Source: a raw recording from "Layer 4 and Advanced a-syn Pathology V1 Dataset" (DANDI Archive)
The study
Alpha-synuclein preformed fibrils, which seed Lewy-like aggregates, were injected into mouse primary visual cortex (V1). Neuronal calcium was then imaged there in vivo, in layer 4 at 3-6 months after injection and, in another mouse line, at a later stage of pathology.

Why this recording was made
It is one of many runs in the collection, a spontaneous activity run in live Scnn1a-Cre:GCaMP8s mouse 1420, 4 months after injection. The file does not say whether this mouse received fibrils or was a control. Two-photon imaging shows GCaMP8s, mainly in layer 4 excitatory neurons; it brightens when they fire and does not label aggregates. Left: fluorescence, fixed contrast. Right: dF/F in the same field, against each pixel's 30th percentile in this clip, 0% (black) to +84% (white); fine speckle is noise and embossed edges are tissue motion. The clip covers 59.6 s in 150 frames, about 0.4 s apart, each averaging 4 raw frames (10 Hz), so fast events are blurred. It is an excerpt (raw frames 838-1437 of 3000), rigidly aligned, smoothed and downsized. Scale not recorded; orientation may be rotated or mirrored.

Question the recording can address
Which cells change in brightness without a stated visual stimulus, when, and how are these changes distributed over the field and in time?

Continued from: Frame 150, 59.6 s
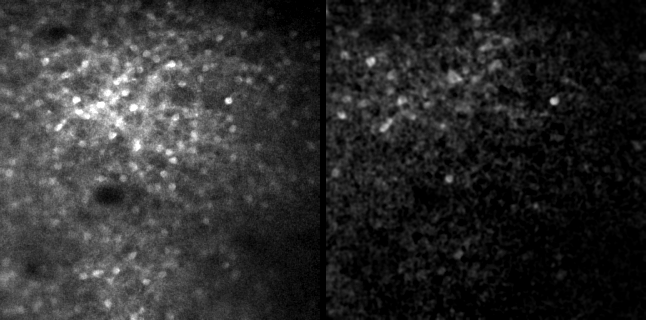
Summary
Layer 4 excitatory neurons, known from other work to combine thalamic input with recurrent excitation, brighten here as spikes admit calcium to GCaMP8s and dim as it is cleared. Activity was sparse for the first 34 s: opening transients decayed by 7.6 s, small, loosely timed groups appeared at 10.4, 12.0 and 18.8 s, and a lull at 30.0 to 30.4 s, with somata sharp, was probably real. It then became about three to four times denser, from about 2.6 to 9.5 of the hundred most responsive sites active at once, until about 51 s. This epoch held wider bouts at 34.4 to 38.0 s, 40.8 to 43.6 s, 44.8 to 46.0 s (mainly the dense patch) and 48.0 to 50.0 s (including the smaller group). One cell deep in the patch stayed raised for about 16 s of it. Afterwards activity narrowed to a persistent sparse-side neuron, the background fell to its lowest at 58.4 s, and another distributed bout was starting at 59.6 s. Background brightness rose and fell with the number of active cells and sometimes locally, so part of the haze is probably neuropil activity. Tissue displacement and field-wide brightness changes also contribute.

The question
The movie answers this partly. Individual neurons clearly brighten without a stated stimulus, in the dense patch, on its sparse side and in the smaller group beyond the gap. Usually only a few to a dozen or so are evident at once, with around 15 or more at 43.2 and 48.4 s, and the active set keeps changing: compare 0.0, 14.8, 33.2, 42.0 and 59.6 s. Some transients last about a second, several over 6 s and the longest about 16 s. The number of cells active together varies about twice as much as expected if each fired at unrelated times, so the bouts are not just chance overlap, although shared motion could inflate this. Staggered onsets and decays argue against one synchronous volley. Less clear are weak cells during displacement (10.0, 32.0, 40.8 s), the source of the field-wide haze, spike timing within averaged frames, and any link to pathology, because treatment is not stated.

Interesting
1. Some neurons keep calcium high for many seconds, notably the deep patch cell from 34.4 to 50 s, the outer-margin cell from 40.8 to about 50 s and the sparse-side cell from 51.2 s. Persistent input or unusual excitability could sustain spiking; slow clearance or high sensor expression could prolong the signal. Duration is clear, cause uncertain. Targeted electrical recording during imaging, compared across fibril-injected and control mice, would separate these.

2. Some sites are active in widely separated bouts: a sparse-flank site at 9.6, 38.0 and 51.2 s, and a patch-flank site at 0.0, 44.8 and 59.6 s. Two sites, in the deep patch and at its margin, were active together from 18.8 s and again around 37 s. A subset of neurons may be preferentially recruited. I am fairly confident that the cells are the same, but not that they form an ensemble. Motion-corrected traces from the full recording, with pairs tested against time-shuffled data, would help.

3. The haze rises by up to 17% across nearly the whole field within a frame or two, mostly when more cells are active, yet at 15.2, 48.0 and 59.6 s it is regional. Broad input to layer 4, perhaps with arousal, could drive it; in layer 2/3 of mouse V1, stimulus-independent neuropil signals are highly coherent over at least 200 µm (PMC5519560). I have moderate confidence for the regional rises and low confidence for the field-wide ones, since focus shifts during movement also change brightness (PMC7318612). Tracking running and pupil size, with a calcium-insensitive reference fluorophore, would test this.

